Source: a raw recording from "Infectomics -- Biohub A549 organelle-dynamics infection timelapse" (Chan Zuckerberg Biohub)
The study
Live human A549 lung adenocarcinoma cells carrying a fluorescent organelle reporter and a viral-infection sensor are filmed on Mantis, a correlative label-free and light-sheet microscope, to follow organelles with and without flavivirus infection. With this marker, nine fields were filmed in an uninfected well (A1) and nine in a Zika virus well (B1, MOI 5).

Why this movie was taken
It is one uninfected control field from well A1, with no virus or vehicle added; it was not chosen for any event. Top panel: fluorescence, green = SEC61B (endoplasmic reticulum), magenta = mCherry infection sensor. From general knowledge, such sensors are anchored in the ER and move into the nucleus once cut by the viral protease. Bottom panel: label-free phase, same field, one plane. 0.186 µm per pixel; 55 frames, 30 min apart, from 3 to 30 h after the other wells were infected. The record lists "39" under empty frames shown black, probably the number of one frame. Fluorescence is a projection that may not span the whole cell depth, shown at gamma 0.7 with fixed contrast; bright parts can saturate. Bleaching, drift and focus are uncorrected. Fields of one well may overlap.

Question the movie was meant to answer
Without virus, how do the ER marker, the sensor's distribution and the cells' appearance behave over this period, as a baseline for the infected well?

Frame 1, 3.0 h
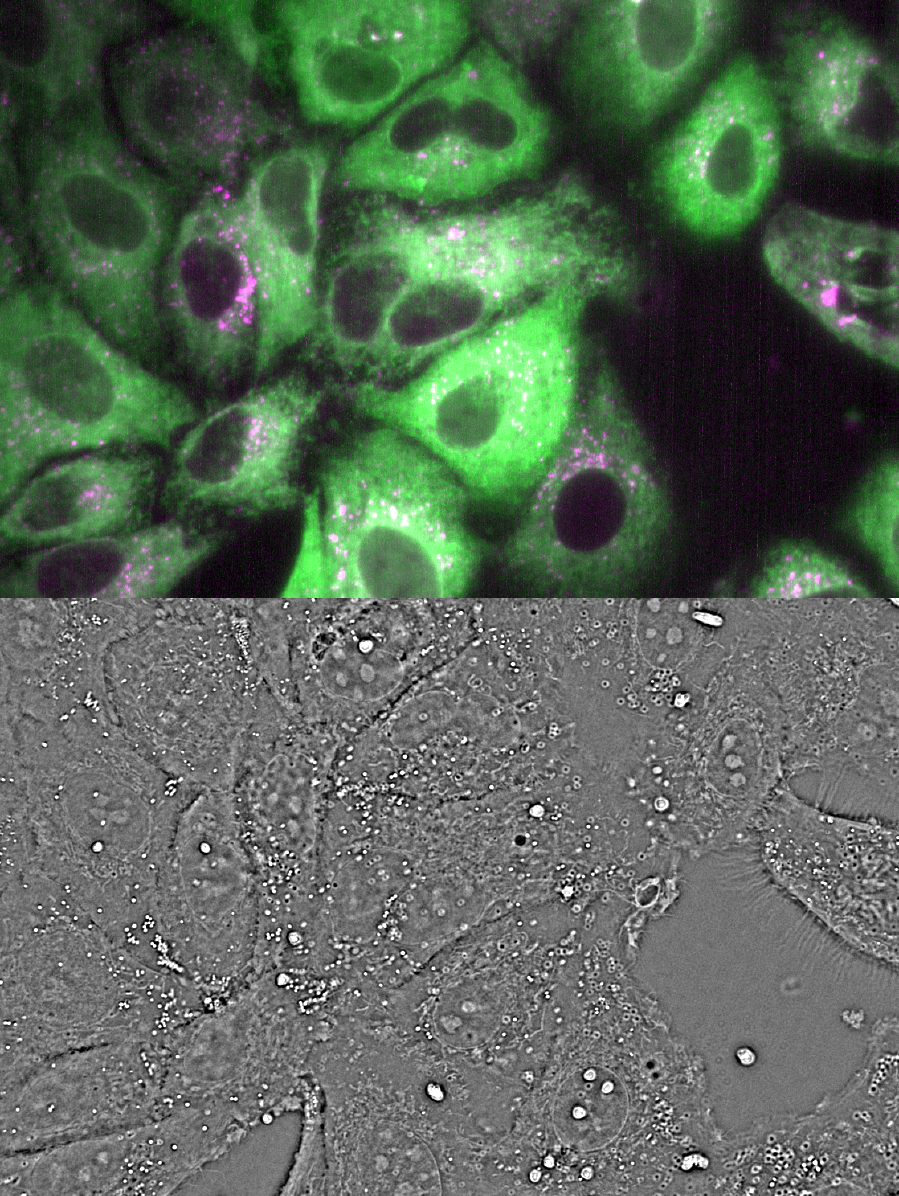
These A549 cells, an epithelial-like lung carcinoma line, form a nearly closed sheet whose endoplasmic reticulum is marked by SEC61B, a subunit of the translocon that feeds new secretory and membrane proteins into the ER. The ER is continuous with the nuclear envelope: SEC61B outlines the two nuclei of a probably binucleate cell, is densest beside them and thins to a lacy network at the cell margin. Brightness differs severalfold between neighbours, most likely from unequal reporter expression, and cell thickness adds to it. The haze over some nuclei is probably ER above or below them.

Flaviviruses replicate on remodelled ER membranes, and their protease should free the sensor to enter nuclei. Without virus, the sensor should stay outside, and here no nucleus is clearly filled with mCherry. Yet it does not simply trace the ER; it gathers in juxtanuclear puncta, heavy in some cells and sparse in others. These may be lysosomes, where mCherry stays fluorescent and can be released from fusion proteins [PMC3931630], or sensor aggregates; no lysosome marker distinguishes them.

Most cells look flat and adherent: phase shows clear nucleoli and many refractile granules or droplets. The cell at the field edge beside open substrate differs. It shows no oval nucleus; ER strands cross an irregular zone that otherwise excludes SEC61B, a bright mCherry cluster lies beside that zone, and fine, probably retraction, fibres line the margin. It may be in early mitosis, but the field edge cuts it. The open substrate leaves room for spreading.

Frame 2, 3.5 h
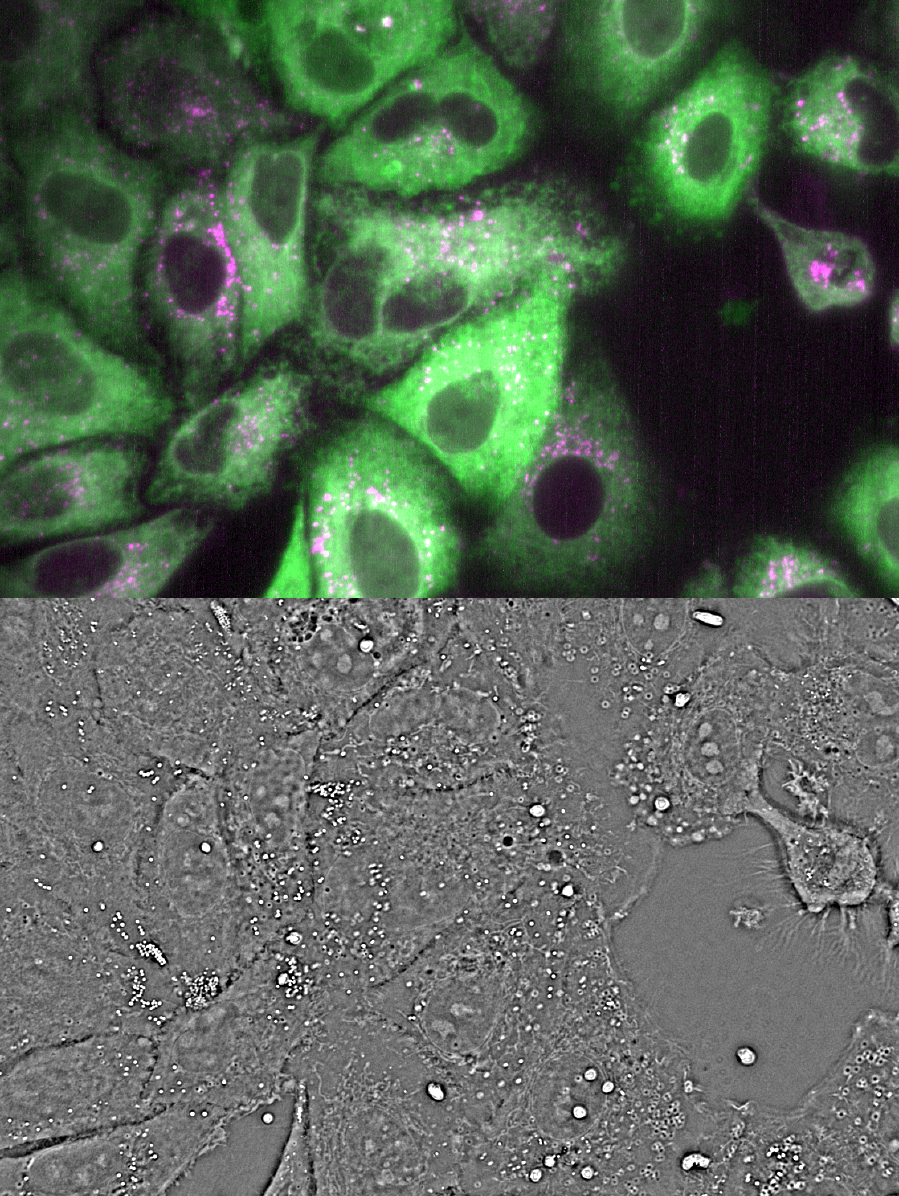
The cell bordering the open substrate is probably dividing. At 3.0 h it was one large body cut by the field edge, without an oval nucleus. Now a compact body stands there, trailing a narrow tail toward its neighbour, and a second body lies at the very edge where the same cell had extended. In the compact body, mCherry puncta flank a small, lobed zone that excludes SEC61B, as condensed chromosomes would after anaphase. The fine fibres fanning to the substrate are retraction fibres, membrane tethers left where adhesions hold while actomyosin pulls the cortex in. Because most of the second body is hidden, rear retraction of a migrating cell is not excluded; nuclei re-forming in both bodies would decide.

Elsewhere the sheet holds together. SEC61B still outlines interphase nuclei and a lacy peripheral ER. The mCherry puncta have changed arrangement within cells, as motile lysosome-like vesicles would, though 30 min is too long to follow any one. No nucleus has clearly filled with sensor, so the contraction comes without any sign of cleavage. The infected well should therefore be read knowing that uninfected cells also round and contract.

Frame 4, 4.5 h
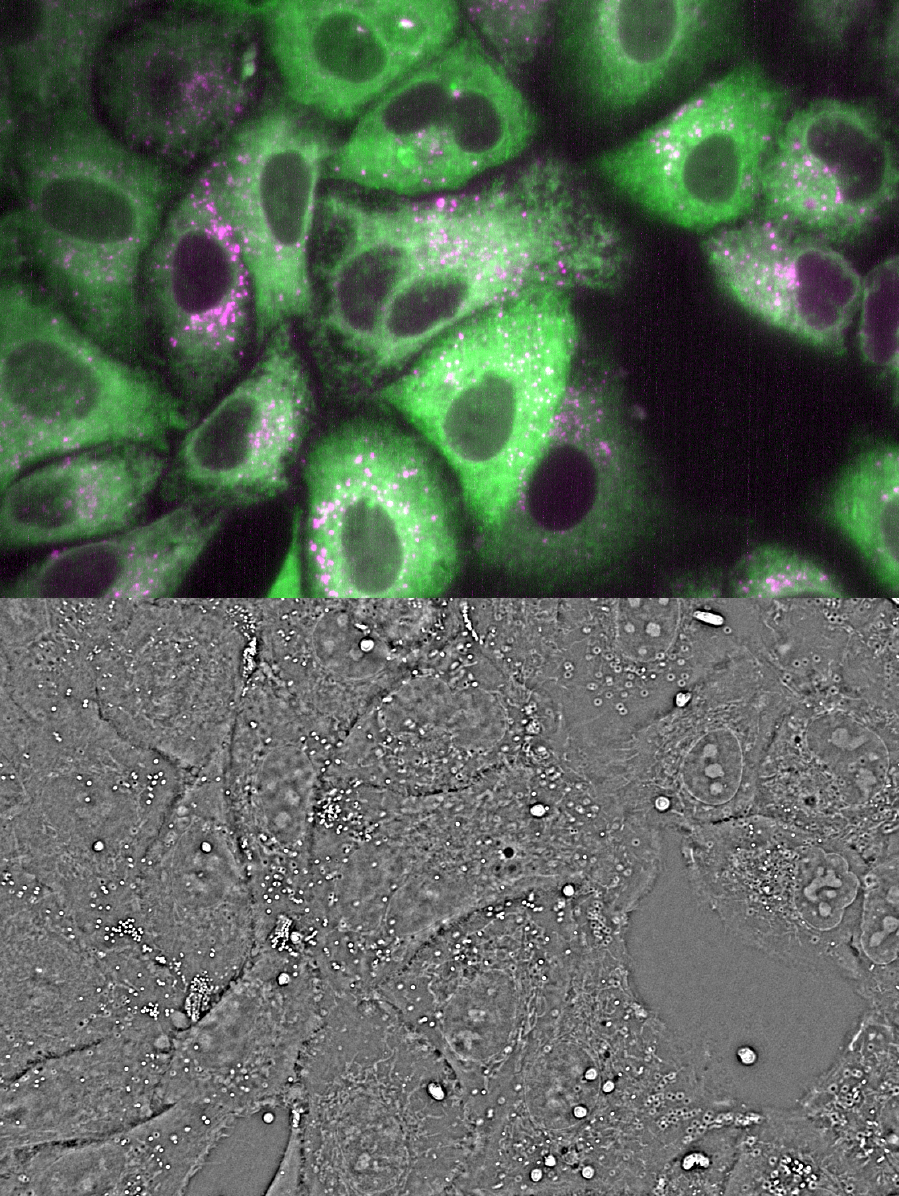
The contracted cell has most likely finished dividing, so its rounding was mitotic and not a passing retraction. By 4.0 h it and the body at the field edge each hold a SEC61B-rimmed nucleus, with nucleoli visible in phase. By 4.5 h both lie flat against their neighbours; the tail and retraction fibres are gone, and the tight mCherry cluster has loosened into puncta beside the nucleus. Actin-driven protrusion and new adhesions probably rebuilt the spread shape. The cleavage itself was cut off by the field edge. The bright neighbour also extends a pointed protrusion along the gap.

SEC61B outlines a folded, lobed envelope in the fully visible daughter: a slit-like fold crosses the nucleus at 4.0 h and its rim is scalloped at 4.5 h. The nucleus at the edge is uneven too, which suits sisters. Envelope closing around still-irregular chromatin could leave such folds, although no chromosomes are labelled.

These nuclei carry only a faint mCherry haze, as do others in this uninfected field, which is a background level and not the filling expected from cleavage.

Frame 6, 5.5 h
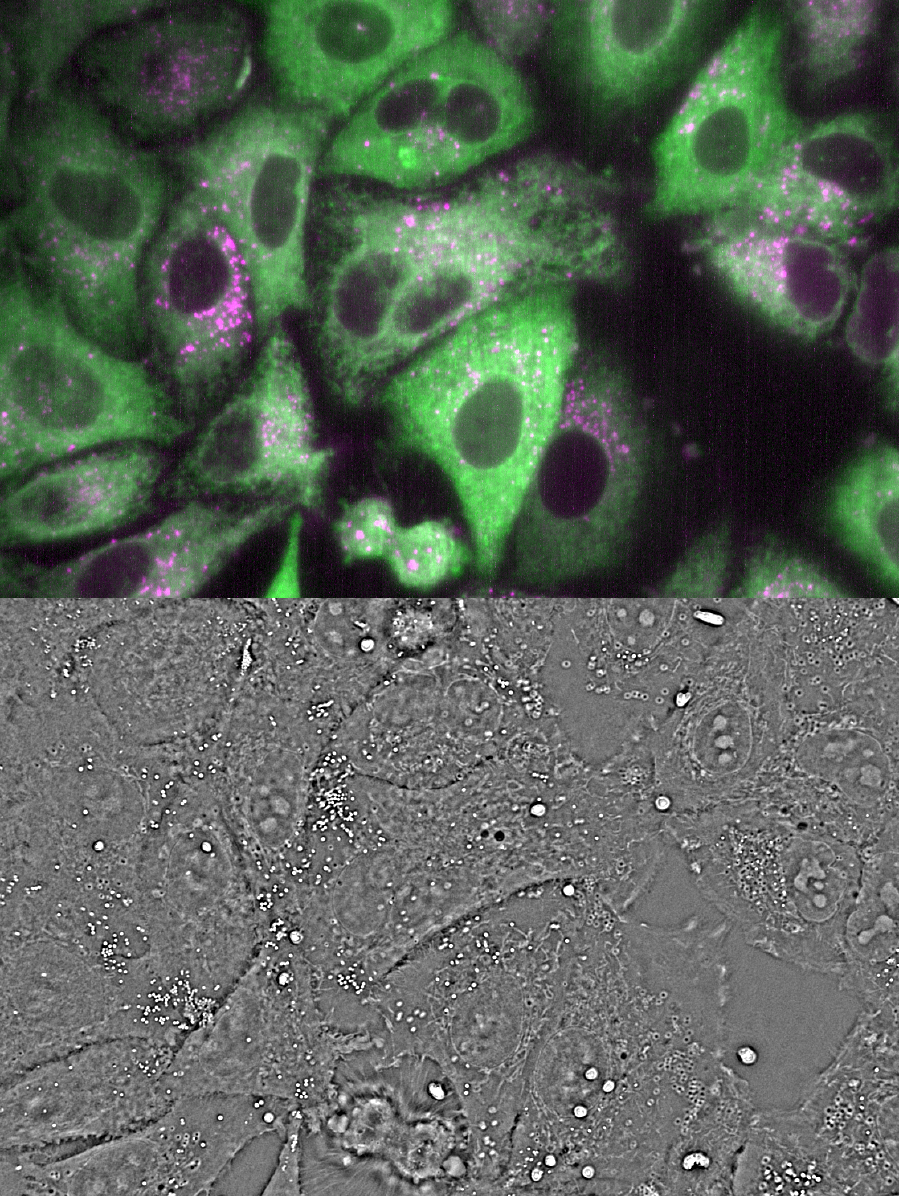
One cell in this sheet, the first that can be followed from its flat stage, has most likely passed from late G2 or prophase to cytokinesis within an hour. At 5.0 h it drew in, its nucleus became rounder, and a spot of SEC61B appeared over the nuclear centre, possibly an infolding envelope. The faint mCherry haze inside that nucleus fell by roughly 40% while its SEC61B haze held, as if a small soluble nuclear pool leaked out when the envelope began to open. By 5.5 h the cell is two small rounded lobes joined by a waist, the shape an actomyosin ring makes. Retraction fibres fan around it, and both lobes hold SEC61B and mCherry puncta, so ER and vesicles seem to be shared out. The lobes show no clear nuclei and their surface is lumpy, so apoptotic blebbing remains possible; re-spreading of two daughters would settle it.

The neighbours already extend toward the vacated space. Phase also shows ruffles at 5.0 h, then thin lamellae across part of the open substrate, where SEC61B is scarcely seen, so actin-driven protrusion probably leads the ER.

No interphase nucleus has clearly filled with mCherry.

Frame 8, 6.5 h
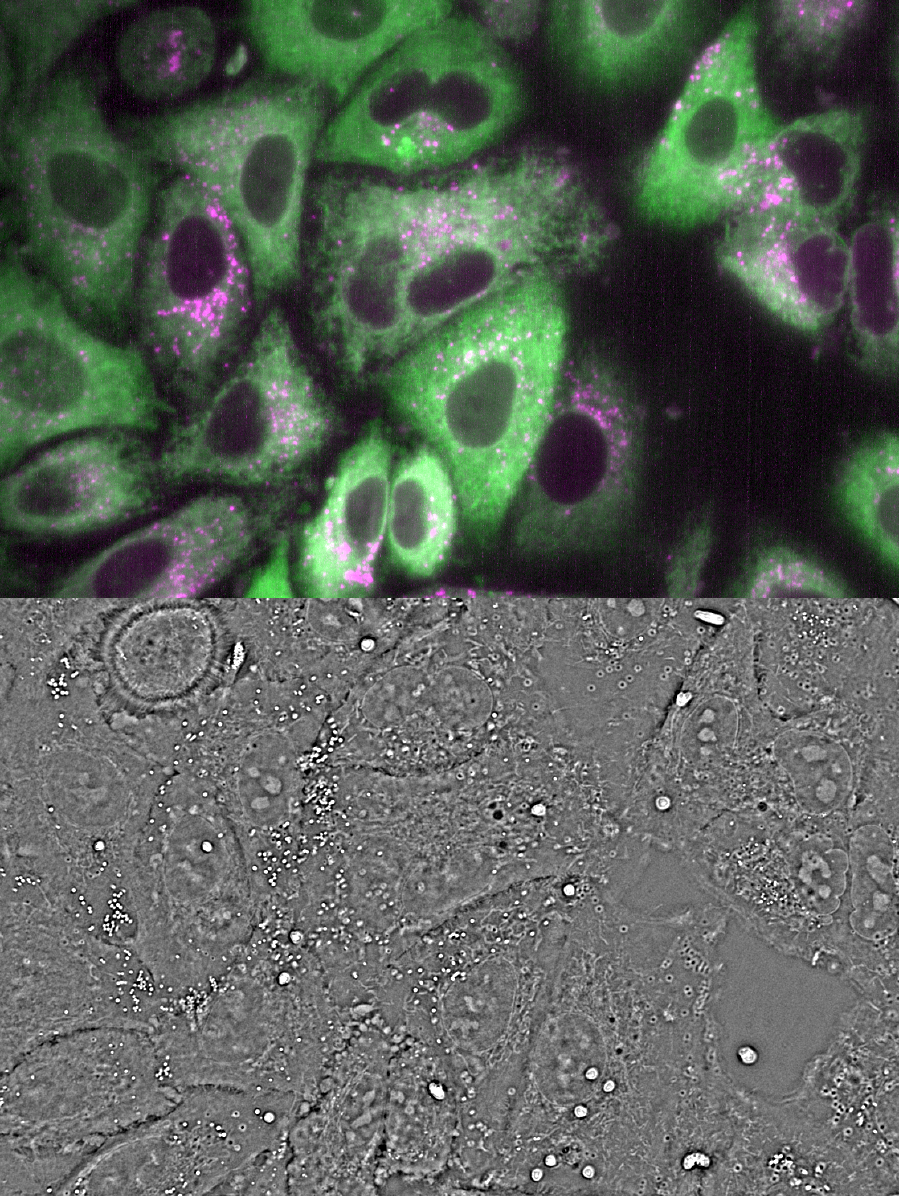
The dividing cell has produced two daughters, which settles the earlier doubt: this was cytokinesis, not apoptotic blebbing. Both lobes had re-spread into tapered cells by 6.0 h, each already with a nucleus. By 6.5 h the nuclei are larger, smooth ovals rimmed by SEC61B, so ER membrane has resealed around the chromatin and nuclear import has probably swelled them. The daughters lie side by side, filling much of the vacated space. One seems to hold more mCherry puncta, as chance partitioning would give. Their nuclei are not filled with sensor, so mitotic mixing of nucleus and cytoplasm did not leave it trapped inside.

A second cell, flat until 6.0 h, has rounded within 30 min. It is ringed by retraction fibres, has a smooth outline and shows no clear nucleus, so it is probably in mitosis. Its mCherry puncta have gathered into a short central band, perhaps vesicles crowded around the spindle. That band should not be mistaken for nuclear sensor.

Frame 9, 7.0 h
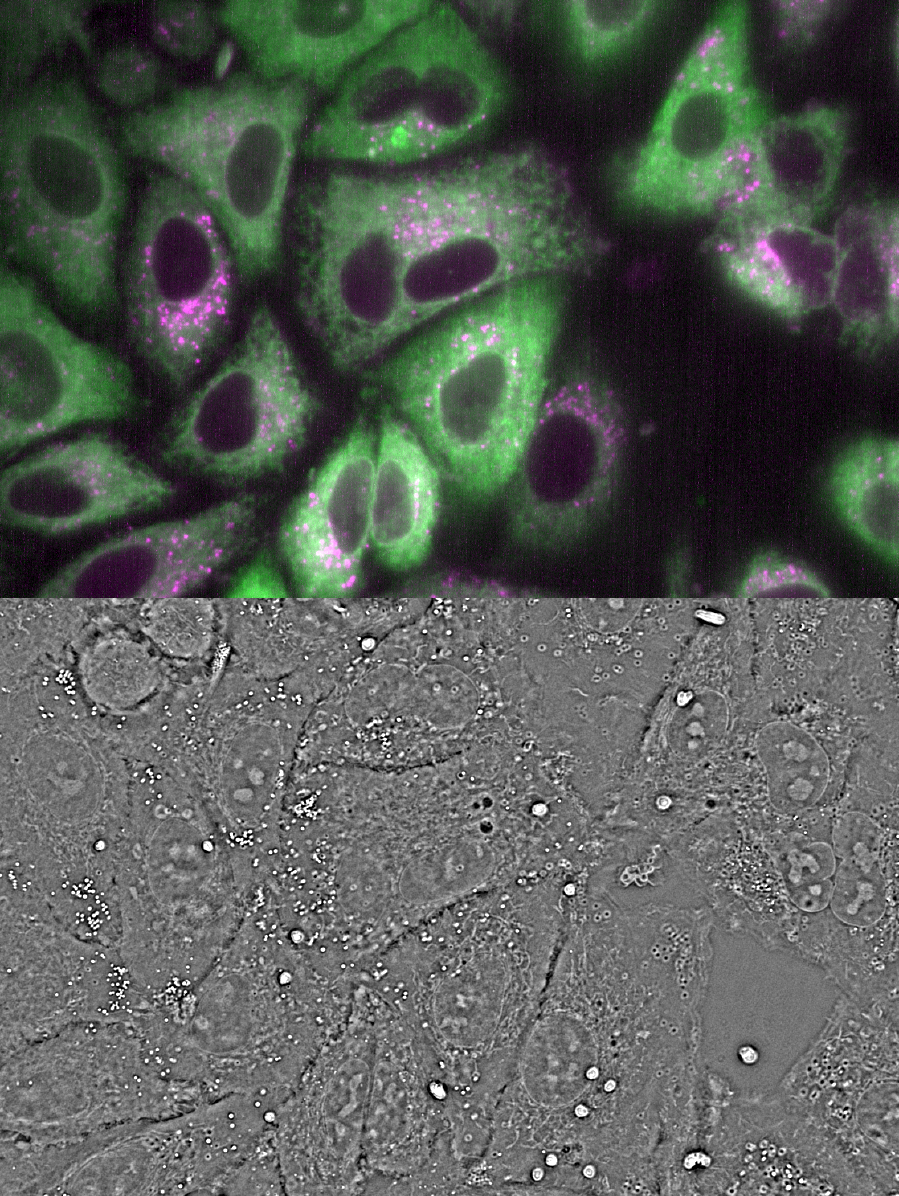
The second rounded cell has split within 30 min into two adjoining round bodies, so its rounding was mitotic, as suspected. It went from flat at 6.0 h to two lobes at 7.0 h, matching the pace of the division completed by 5.5 h. Most visible mCherry puncta are in one lobe and few in the other, so the central band was probably not shared evenly; part of each lobe may lie outside the imaged depth. Re-spreading should follow if both daughters are healthy.

The earlier daughters remain pressed together, but their SEC61B-rimmed nuclei have lengthened, consistent with continued nuclear import and flattening as the cells spread. Puncta now line the outside of one nucleus.

In the cell with two nuclei, the haze over them is clearing, but both markers dim across the whole field at the same time, so a change in imaged depth explains it better than ER moving away. The lobed nuclei beside the gap remain folded, so their shape outlasts their probable division by hours. No nucleus has clearly filled with sensor.

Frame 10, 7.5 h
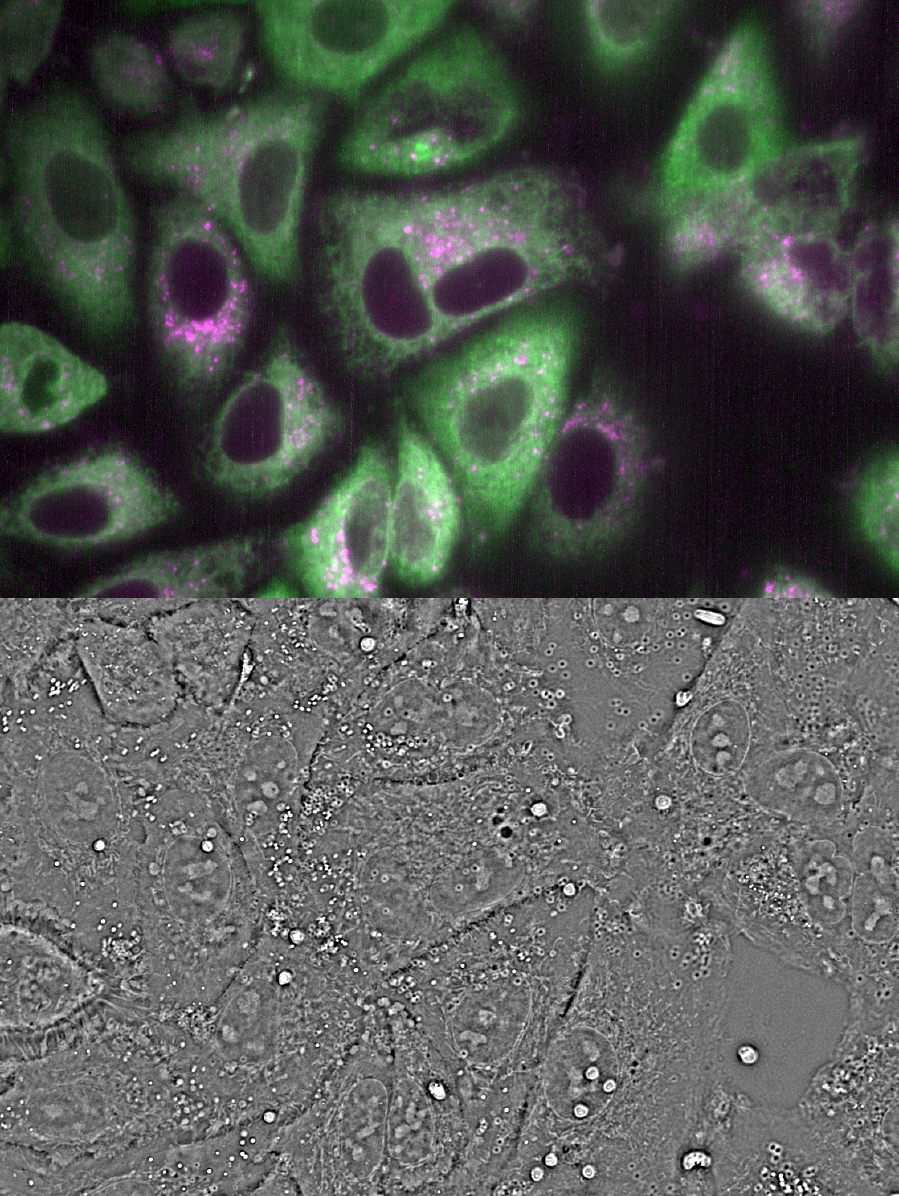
A third cell, at the field edge, is probably entering mitosis. It was spread with an oval nucleus at 7.0 h and is now a compact, pointed body with retraction fibres all around its margin. In place of that nucleus lies a smaller, curved region that excludes SEC61B, as condensed chromosomes do once the envelope opens and ER is pushed outward. That would suit prometaphase, but no chromosomes are labelled, and simple contraction with a crumpled nucleus remains possible. Division in the next hour would decide.

The second pair of daughters has begun to re-spread, as expected: the round bodies have become flatter and angular, still touching, and mCherry remains stronger in one. The first pair is tapering apart at one end while their nuclei stay side by side, so adhesion and migration are probably reshaping them.

In the cell with two nuclei, both are now sharply outlined and free of haze, as the whole field dims further in both markers; this is a shift in imaged depth, not a rearranged ER. No nucleus has clearly filled with sensor, so this baseline holds through repeated divisions.

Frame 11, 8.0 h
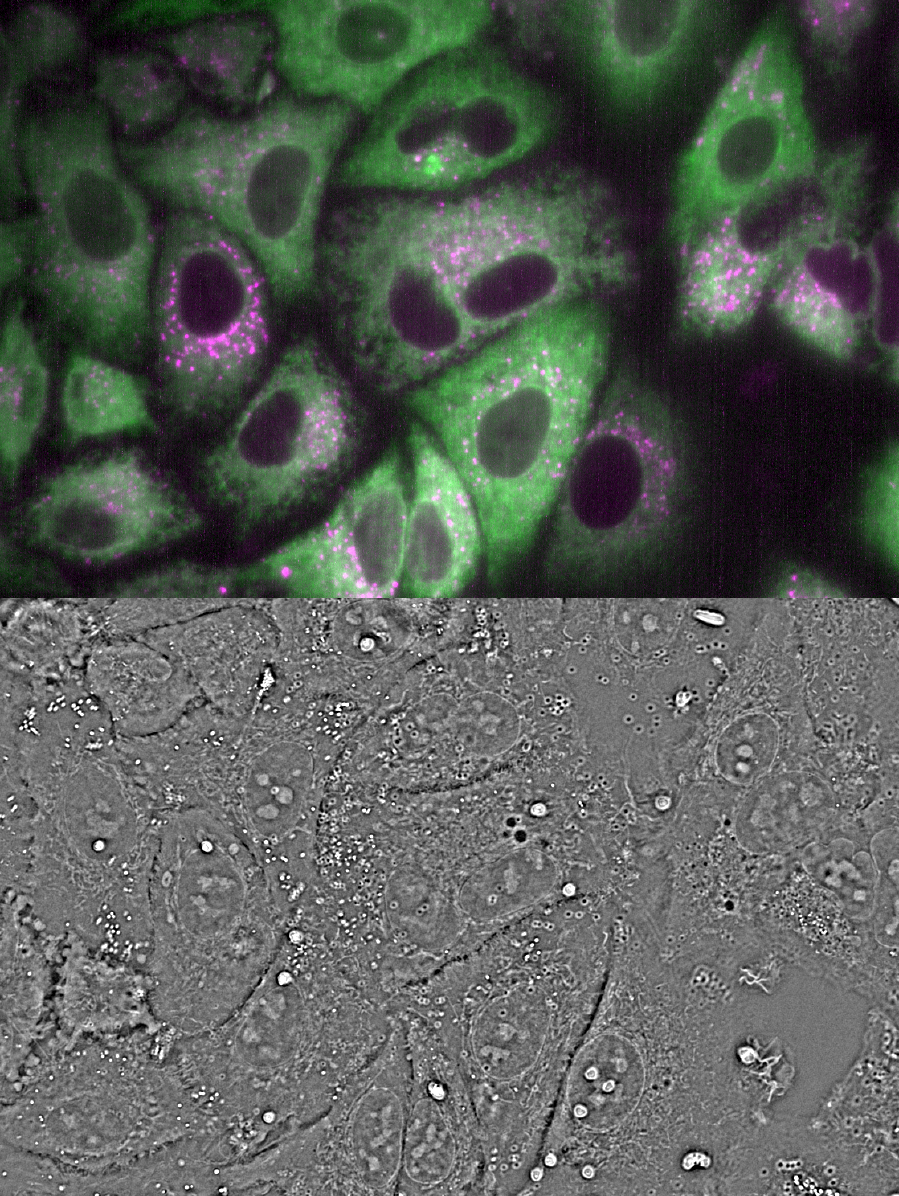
The third cell has most likely divided, so the mitotic reading of its rounding at 7.5 h now looks right. Where one compact body stood, two smaller ones lie side by side with a gap between them. Both carry SEC61B and mCherry puncta, so ER and vesicles seem to have been shared out. Neither shows a clear nucleus yet, and their margins are rough in phase, as expected soon after cytokinesis when the cortex blebs and ruffles. The inner daughter is already angular, so re-attachment has probably begun.

The second pair of daughters keeps flattening, while the first pair's nuclei are broader and more evenly outlined by SEC61B, which fits continued spreading and nuclear growth. Lamellae have probably narrowed the open substrate further, still with almost no SEC61B in them.

The lobed nucleus beside the gap is sharply notched and carries a faint, even mCherry haze, more visible now but comparable to its neighbour's. Its adjacent cell's puncta sharpened too, so focus may contribute; this is not clear sensor filling.

